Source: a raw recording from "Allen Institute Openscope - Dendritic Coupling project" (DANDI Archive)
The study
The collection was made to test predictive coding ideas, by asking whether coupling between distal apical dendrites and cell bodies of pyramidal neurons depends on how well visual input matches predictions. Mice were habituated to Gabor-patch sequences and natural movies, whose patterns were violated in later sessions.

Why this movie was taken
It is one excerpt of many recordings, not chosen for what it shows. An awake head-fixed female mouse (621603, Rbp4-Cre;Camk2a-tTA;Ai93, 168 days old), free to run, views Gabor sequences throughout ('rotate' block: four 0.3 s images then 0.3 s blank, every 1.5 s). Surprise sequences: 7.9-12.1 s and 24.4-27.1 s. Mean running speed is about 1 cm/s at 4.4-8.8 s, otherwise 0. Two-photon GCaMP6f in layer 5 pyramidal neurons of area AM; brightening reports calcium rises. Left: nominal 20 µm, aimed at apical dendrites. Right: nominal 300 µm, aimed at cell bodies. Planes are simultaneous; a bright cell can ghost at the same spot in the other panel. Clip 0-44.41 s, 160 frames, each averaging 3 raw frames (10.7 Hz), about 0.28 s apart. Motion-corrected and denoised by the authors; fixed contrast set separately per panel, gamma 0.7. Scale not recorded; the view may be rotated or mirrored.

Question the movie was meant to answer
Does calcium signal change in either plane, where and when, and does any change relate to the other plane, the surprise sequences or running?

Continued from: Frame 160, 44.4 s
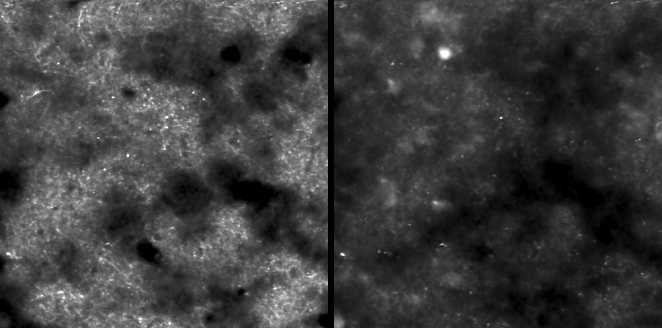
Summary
Layer 5 pyramidal neurons of AM fired in sparse, staggered calcium transients rather than as a population. In such neurons, back-propagating spikes or dendritic calcium spikes can link soma and tuft, and GCaMP6f reports the resulting calcium rises with a lag. One soma dominated: already bright at 0 s with a second flare near 1.5 s, it burst again at about 14.0, 16.2, 24.0, 29.6-31, 35 and 42.6 s, each time recovering slowly. Around running (4.4-8.8 s, known only as 2.2 s averages) at least ten cells took turns, for example at 4.7, 5.9, 6.4 and 7.8 s. Separate bursts continued during the first surprise (8.7, 10.1, 11.7 s) and after it. At 36.0-39.7 s four of the running-bout cells fired again with the mouse still. Most of the shallow mesh stayed stable, but discrete processes lit for a few tenths of a second, several repeatedly.

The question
Calcium clearly changes in both planes, in individual somata and in thin shallow processes. The two planes are related: three somata each fired twice with the same set of offset, elongated shallow segments (4.7 and 8.7 s; 5.9 and 36.0 s; 30.2 and 31.5 s). For these, the shallow patterns matched far better between a cell's own two events (correlation 0.41-0.46) than between different cells (mean about 0.02). This strongly suggests soma-tuft coupling, although no trunk is traced and axons sharing the same drive are not excluded. Weaker or single pairings occur at 6.3 and 39.7, 7.5-8.1, 10.1, 14.0-14.8, 21.8-22.1 and 42.2-42.5 s. Recruitment is densest during running, but one bout cannot separate this from chance, and a recording of the same mouse at rest shows clusters nearly as dense. Neither surprise evokes a common response in either plane, and cells started firing about as often in the surprises as in other still periods. The 24.0 s burst began before the second surprise. Two surprises, the first overlapping the end of running, cannot exclude weak effects. Repeated pairings with and without running agree with V1 work finding coupling unchanged by locomotion (PMC6974354).

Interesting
1. The dominant soma's shallow partner varied between bursts. The same flanking segments flickered at 16.2, 24.0 and 35.2 s, lit strongly at 42.7 s, and stayed dark at 14.2 and 29-31 s. Graded tuft invasion would fit the loss of some somatic events on the way to the tuft in V1 (PMC6974354). Confidence is moderate that the segments recur with the soma, low to moderate on cause; volumetric imaging to trace the trunk, with somatic recording of spike rate, would test it. Its 2-3 s recoveries could instead reflect calcium overload or poor health.

2. Distinct shallow groups accompanied distinct somata even where they overlap. The process lit at 5.9 and 36.0 s crosses the curved one lit at 4.7 and 8.7 s, yet each followed its own cell. Confidence is high for repeated co-activity, moderate that each is one neuron; single-cell filling and longer recordings with shuffled-time correlations would test it.

3. One oblique shallow process lit along its length at 10.1, 21.2, 38.5 and 41.6 s, with no soma at its position and no consistent partner. It could be a dendrite of a cell outside the deep plane, an axon, or a branch with local events. Confidence is high that it is the same process, low on cause; sparse labelling, or calcium imaging with dendritic channel or NMDA-receptor block, could distinguish these.

